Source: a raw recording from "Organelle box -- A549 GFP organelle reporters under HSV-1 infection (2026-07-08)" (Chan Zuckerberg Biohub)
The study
Live A549 human lung adenocarcinoma cells, each well carrying one GFP organelle marker, are left uninfected or given mCherry-tagged herpes simplex virus 1 (HSV-1) at MOI 3 and imaged on a spinning-disk confocal. For this marker there are 32 infected fields (wells B4, C4) and 18 uninfected fields (A4, D4).

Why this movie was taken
It is one of many fields collected to record organelles, cell shape, nuclei and viral signal together over time; it was not chosen for what it shows. Four panels of the same field: top left, GFP-PEX3 (peroxisomes), a maximum projection that may not span the whole cell depth; top right, label-free phase, one plane; bottom left, the virus's mCherry, which fills infected cells, one plane; bottom right, Hoechst (DNA), one plane. Seven frames, at 0, 3, 6, 9, 12, 15 and 18 h after virus was added; 0.351 µm per pixel. Cells can move, divide or detach unseen between frames. Fluorescence is shown at fixed contrast with gamma 0.7; the brightest parts can saturate. Bleaching, drift and focus are uncorrected.

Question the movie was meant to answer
Do peroxisomes, cell shape, nuclei and the viral mCherry signal change over 18 h after virus is added, and if so when and in which cells?

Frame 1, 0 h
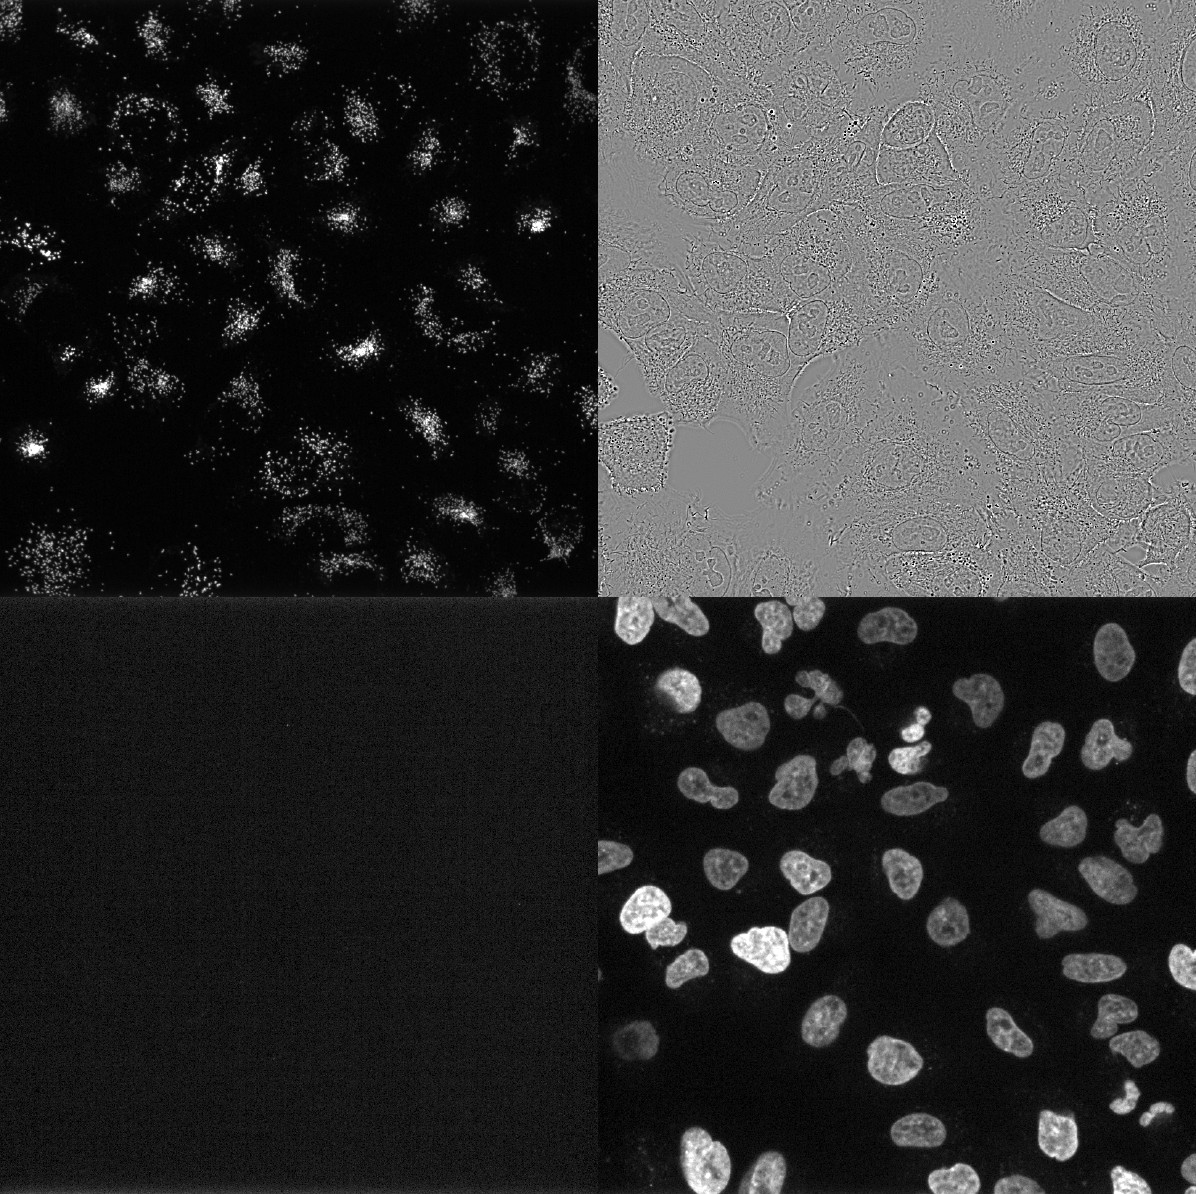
A549 lung epithelial cells form a spread, nearly confluent sheet here, and HSV-1 has just been added. Each cell carries peroxisomes, small organelles that oxidise very-long-chain fatty acids, begin ether-lipid (plasmalogen) synthesis and handle hydrogen peroxide. GFP-PEX3 marks their membranes, where PEX3 helps insert membrane proteins. In other work, peroxisomes also carry the antiviral adaptor MAVS, and HSV-1 infection increased their number, probably supplying plasmalogens for virion envelopes. HSV-1 delivers its DNA to the nucleus, where it is transcribed, replicated and packaged, so the experiment asks whether peroxisomes, nuclei and cell shape change as viral expression rises. At MOI 3, random delivery would in theory reach about 95% of cells, though probably not in synchrony.

No cell yet shows viral mCherry above background, as expected before viral genes are expressed; this does not exclude bound or entering virus. Peroxisomes are discrete puncta, gathered densely beside the nucleus in some cells and scattered through the cytoplasm in others, so the population starts out varied. Most cells are flat, with visible nucleoli and textured chromatin. Several nuclei are already lobed or broken into pieces, and a few stain brightly, so these abnormalities predate any viral effect and cannot later be credited to infection by themselves.

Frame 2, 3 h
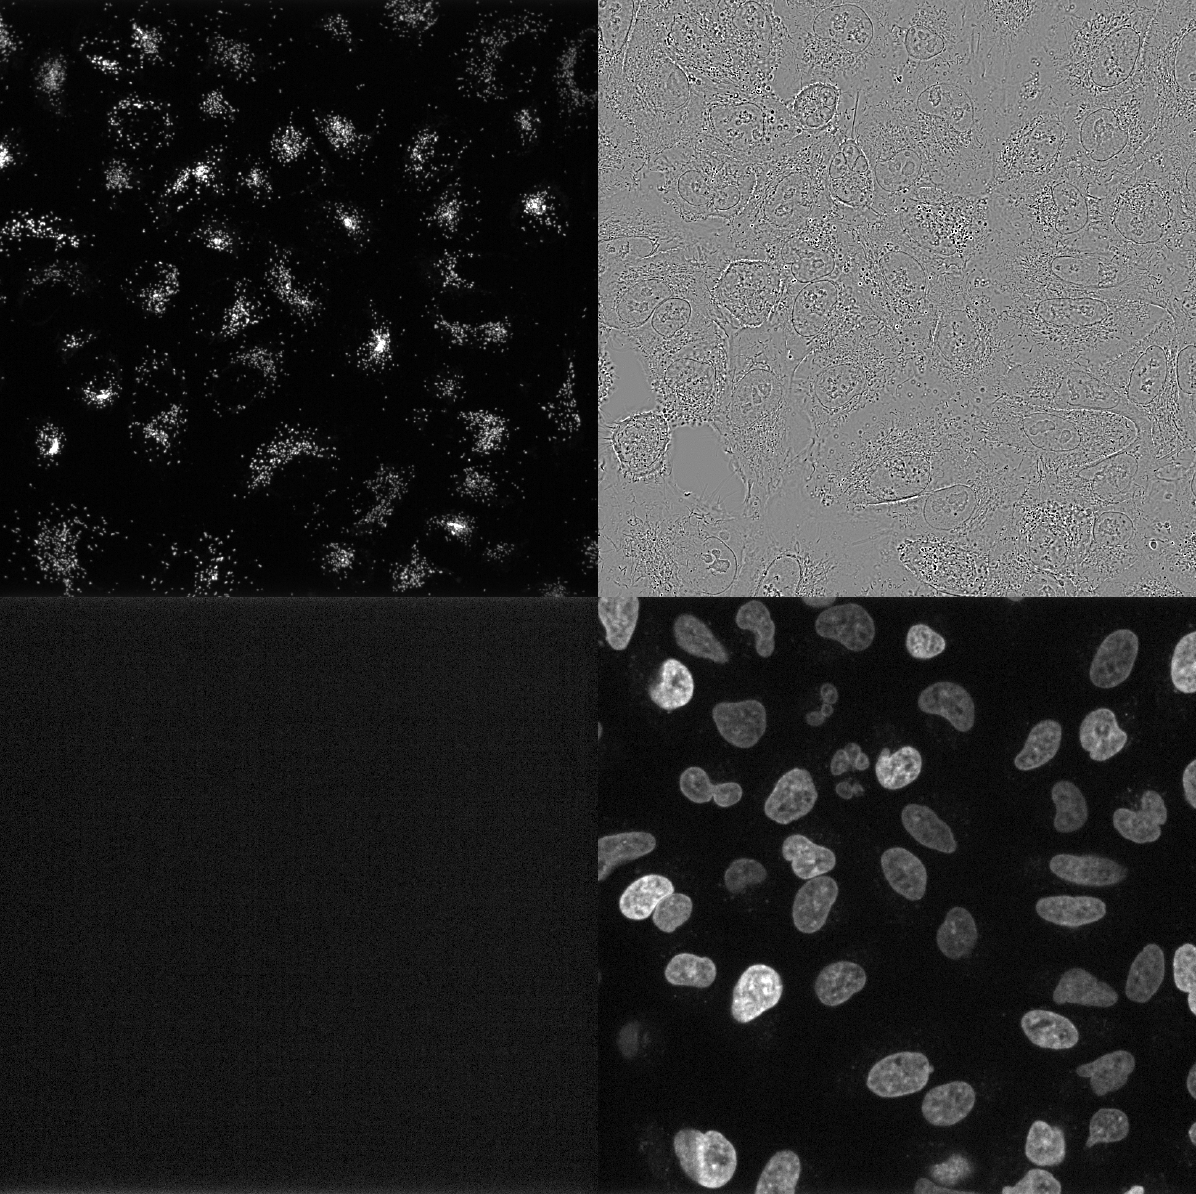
Any infection is still in its pre-reporter stage: no cell shows viral mCherry above background at 3 h. In other HSV-1 work, incoming genomes reach the nucleus and immediate-early genes switch on within the first few hours; in Vero cells the viral regulator ICP4 already formed nuclear foci at 2 h (PMC6832731). Infection may therefore be under way here, with too little fluorescent protein made and matured to detect.

Meanwhile the sheet behaves like a motile epithelium. Nuclei shift and turn, and cells bordering the cell-free gap spread into it and narrow it, while one neighbour has contracted into a compact, sharply outlined cell. Uninfected fields also spread over this interval, so none of this can be assigned to the virus.

Peroxisomes stay punctate, with no consistent change across cells. Some have regrouped, such as a broad scatter in one large cell that now forms an arc, probably as the cell reshaped and microtubules repositioned them. Most nuclei keep their textured chromatin and nucleoli, without an obvious replication-compartment pattern. A two-lobed nucleus and fragmented ones persist, so these shapes can be long-lived.

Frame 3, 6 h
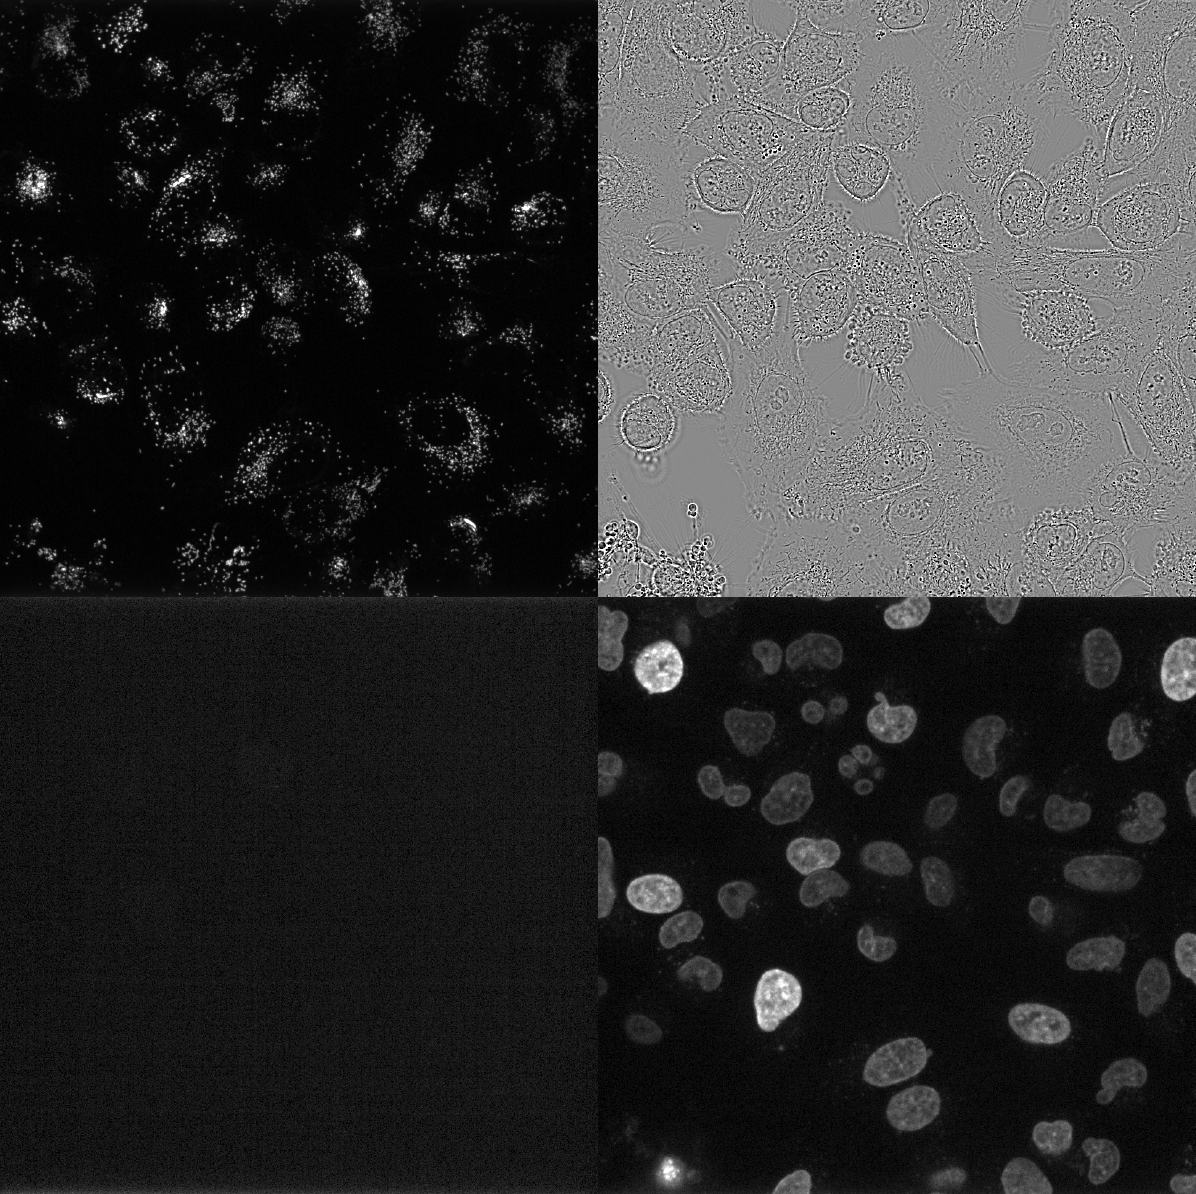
The sheet has switched from spreading to contracting, and virus is the likely cause. Many cells have pulled in and rounded, opening cell-free spaces between neighbours and leaving thin retraction fibres on the substrate, while others remain flat. Uninfected fields stay flat or keep filling gaps at 6 h, which argues against a general stress response. Loss of adhesion and actin tension probably drives the rounding, as in other HSV-1 work. Viral expression is only just detectable: one rounded cell, and more doubtfully a second, shows extremely faint mCherry, so most contraction runs ahead of the reporter.

One cell beside the original gap has broken into blebs around a small, bright, condensed DNA mass, consistent with apoptosis. Its cause is unknown.

Nuclei stain about 40% less with Hoechst than at 3 h, a larger fall than in the uninfected fields, and several look smaller or more indented. Altered chromatin could contribute, although rounding lifts nuclei and a single plane then cuts them differently. No clear replication-compartment pattern appears. Peroxisomes remain punctate; some form crescents or rings around the nucleus, but such arrangements were present at 0 h and also occur without virus, so they show no specific response and no increase in number.

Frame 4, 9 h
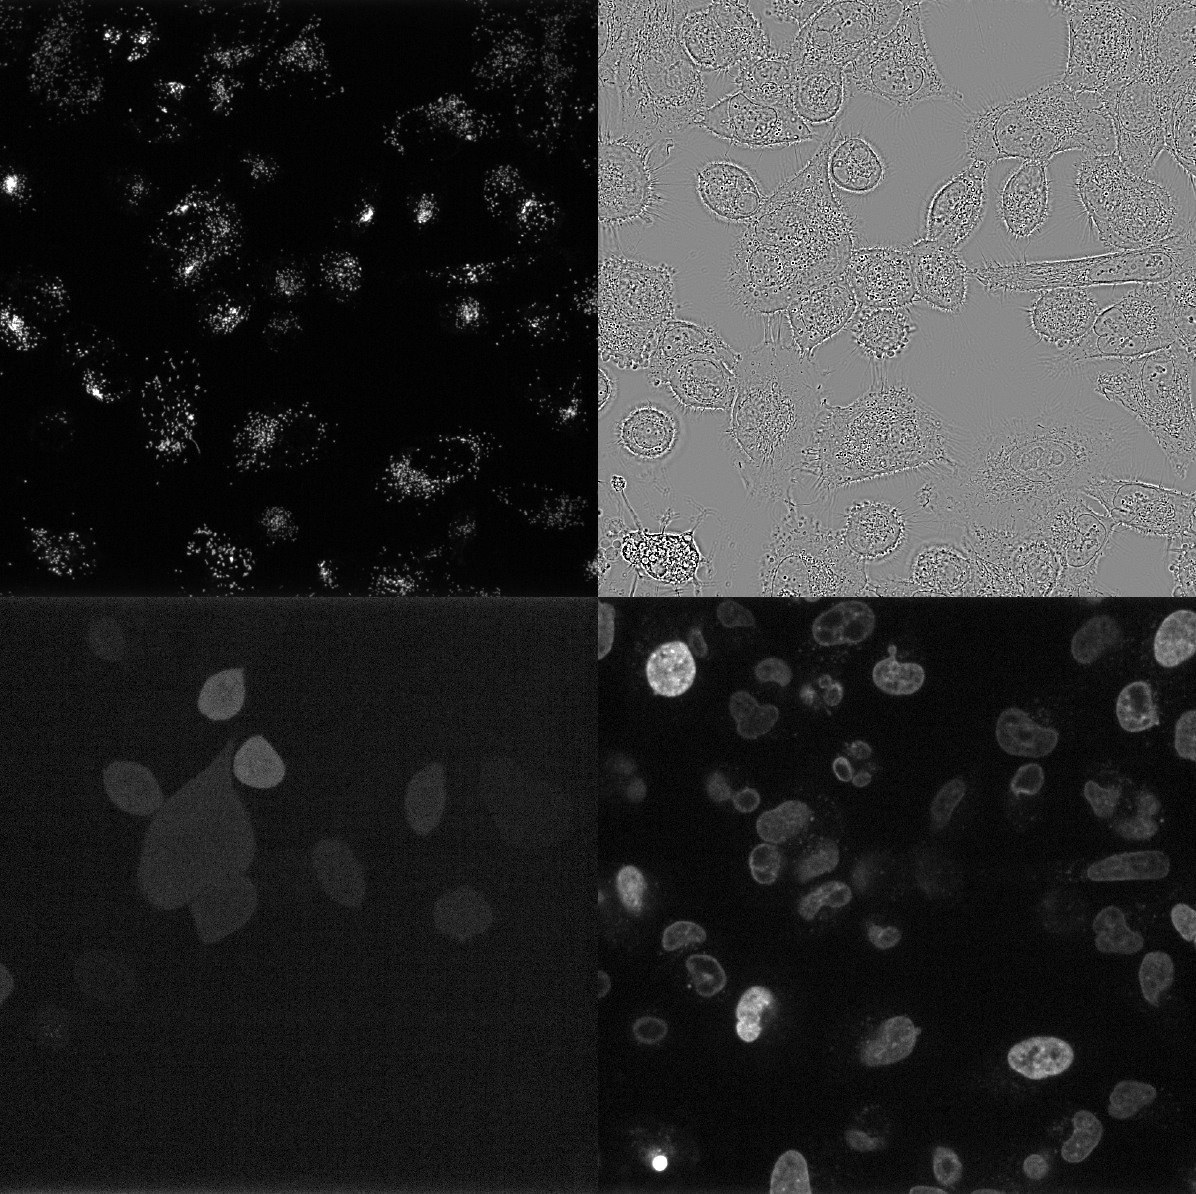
HSV-1 has now clearly entered productive gene expression in a subset of cells: mCherry fills about a dozen, from bright to barely above background. Several were already rounded at 6 h, when nearly all lacked detectable reporter, so their contraction preceded it and was probably viral in origin. Other rounded cells remain dark. Uninfected fields show only isolated rounded cells at 9 h, some with mitotic chromosomes, so many of these dark cells may be infected below detection, though rounding alone does not prove it.

Nuclei have changed too. In several mCherry-positive cells, including multinucleated ones, Hoechst now forms a thin rim around a dim interior. This fits replication compartments expanding and pushing host chromatin to the envelope. Some nuclei show similar voids without visible mCherry, so they may also be infected below detection. The large, brightly stained nuclei mostly keep their texture.

One broad mCherry-positive area holds several nuclei at even intensity, perhaps through virus-driven fusion, though overlapping cells could look alike.

Peroxisomes remain punctate, compacted in some positive and negative cells but dispersed in others, so clustering does not track mCherry. The blebbed cell's DNA has condensed into a bright sphere, supporting death.

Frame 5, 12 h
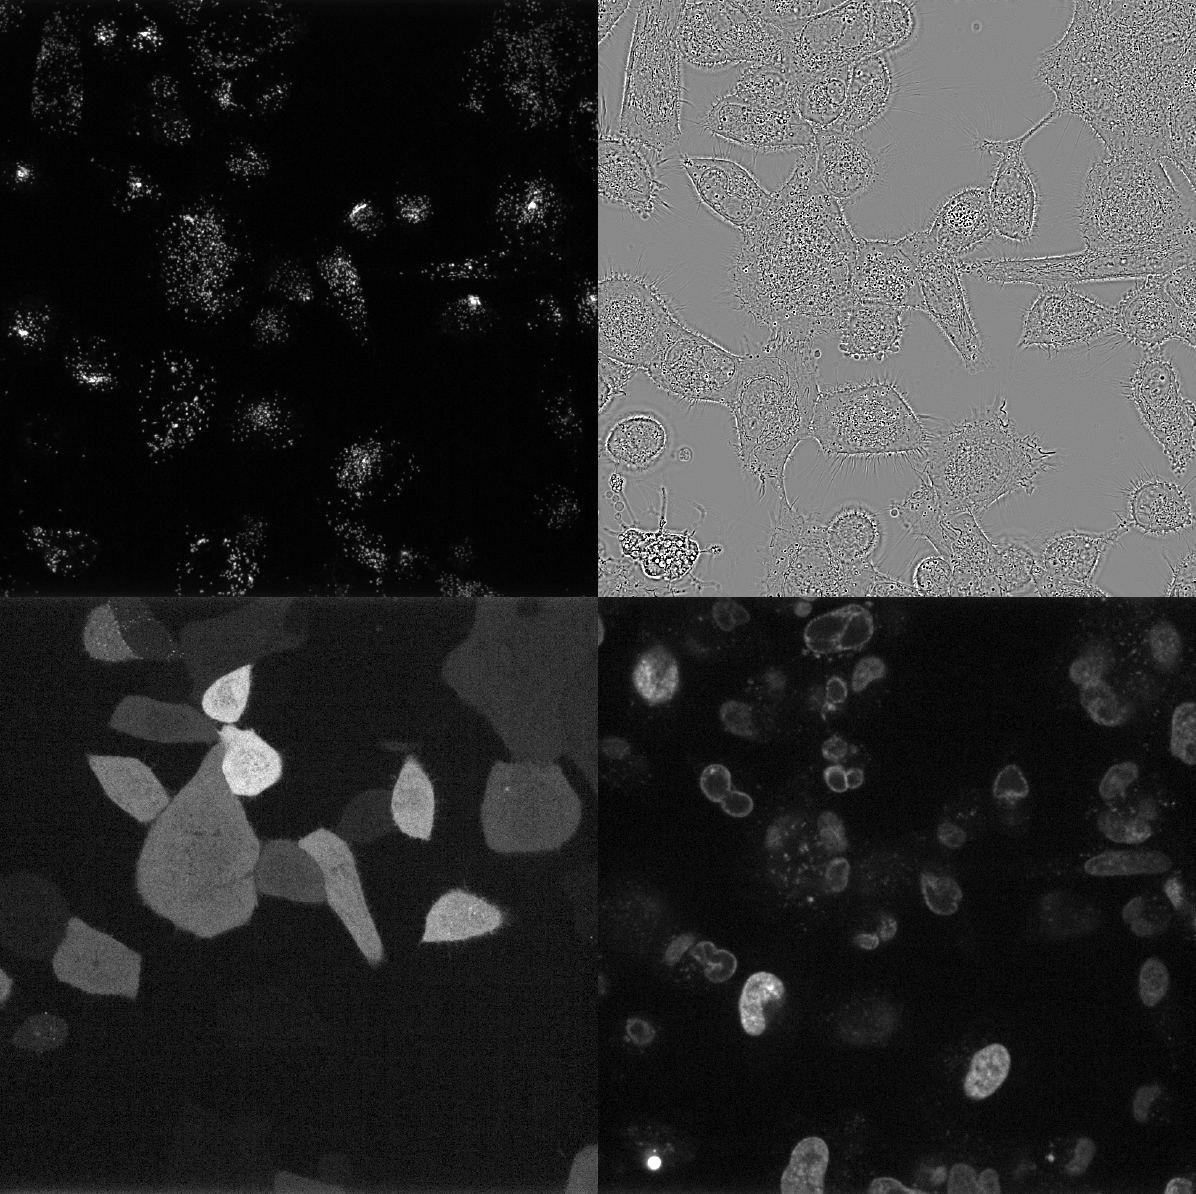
Productive infection has both intensified and spread: every clearly mCherry-positive cell at 9 h is brighter, and about 20 cells or merged areas now show signal. The two earliest bright cells still lead, so the stagger probably reflects differences in viral dose or entry time, though new positives could also be secondary infections.

Several positive cells have changed from rounded to angular or spindle-shaped, so the earlier contraction is partly reversible despite strong viral expression.

Fusion now looks more likely. The large multinucleated area has become continuous with the neighbour below it, and its peroxisomes, previously patchy, are scattered throughout, as expected if cytoplasm were shared. A second broad, faintly positive area also holds several nuclei and dispersed peroxisomes. Other positive cells keep tight clusters, and no general rise in peroxisome number is evident.

More nuclei show hollow, rimmed chromatin, consistent with advancing replication compartments. Most of the large, bright, textured nuclei lie in cells still dark for mCherry, probably uninfected or delayed, but at least one sits in a cell that is just turning positive, so texture alone does not mark an uninfected cell.

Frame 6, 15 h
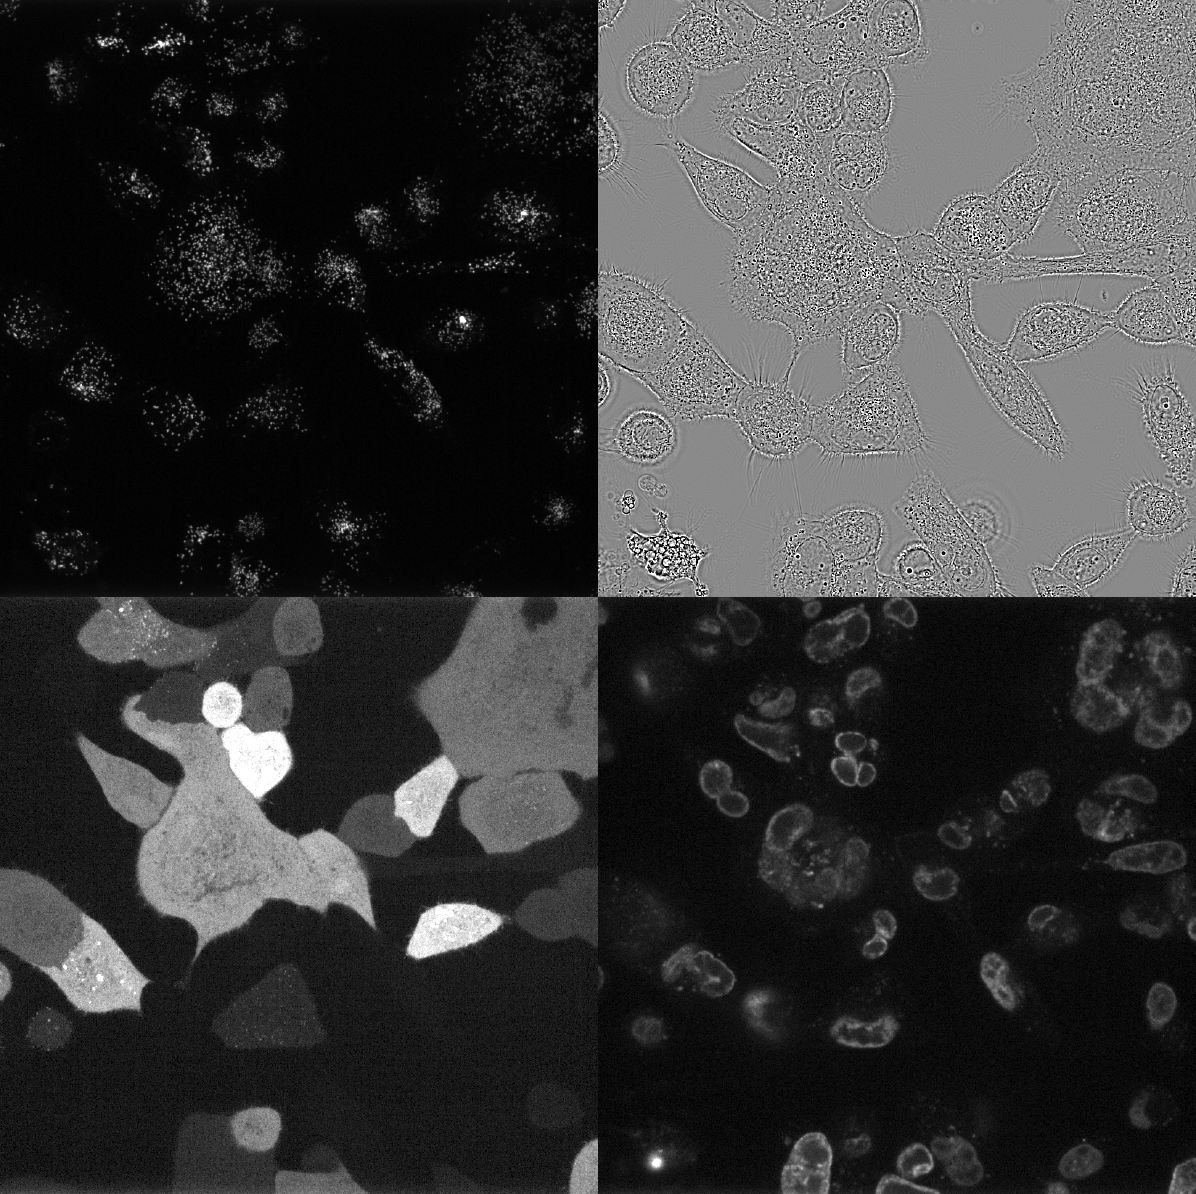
Cell fusion is now strongly supported. The large multinucleated area has become continuous with the dim cell beside it: that cell held about half the syncytium's mCherry at 12 h and now nearly matches it, and its peroxisomes have joined the scatter, as expected when cytoplasm mixes. A faint cell above has probably joined too, for its place is taken by a bright arm continuous with the syncytium, although its peroxisomes are still a separate cluster. The spindle-shaped cell is less certain, because a small step in mCherry, a visible boundary and its own peroxisome cluster remain. HSV-1 glycoproteins at the cell surface probably drive fusion. Most of the syncytium's nuclei have gathered centrally. The second broad area is much brighter and holds a group of rimmed nuclei.

Infection also keeps advancing elsewhere, with most positive cells brighter and new faint ones appearing. At least one nucleus that was large, bright and textured at 12 h now has rims and voids in a faintly positive cell, favouring delayed infection there. A spindle cell without visible mCherry shows similar chromatin.

One of the two earliest bright cells has rounded into a compact sphere. Bright mCherry puncta in a few cells could be endosomes or aggregates. Several tight peroxisome clusters have loosened, but others persist, without a clear rise in number.

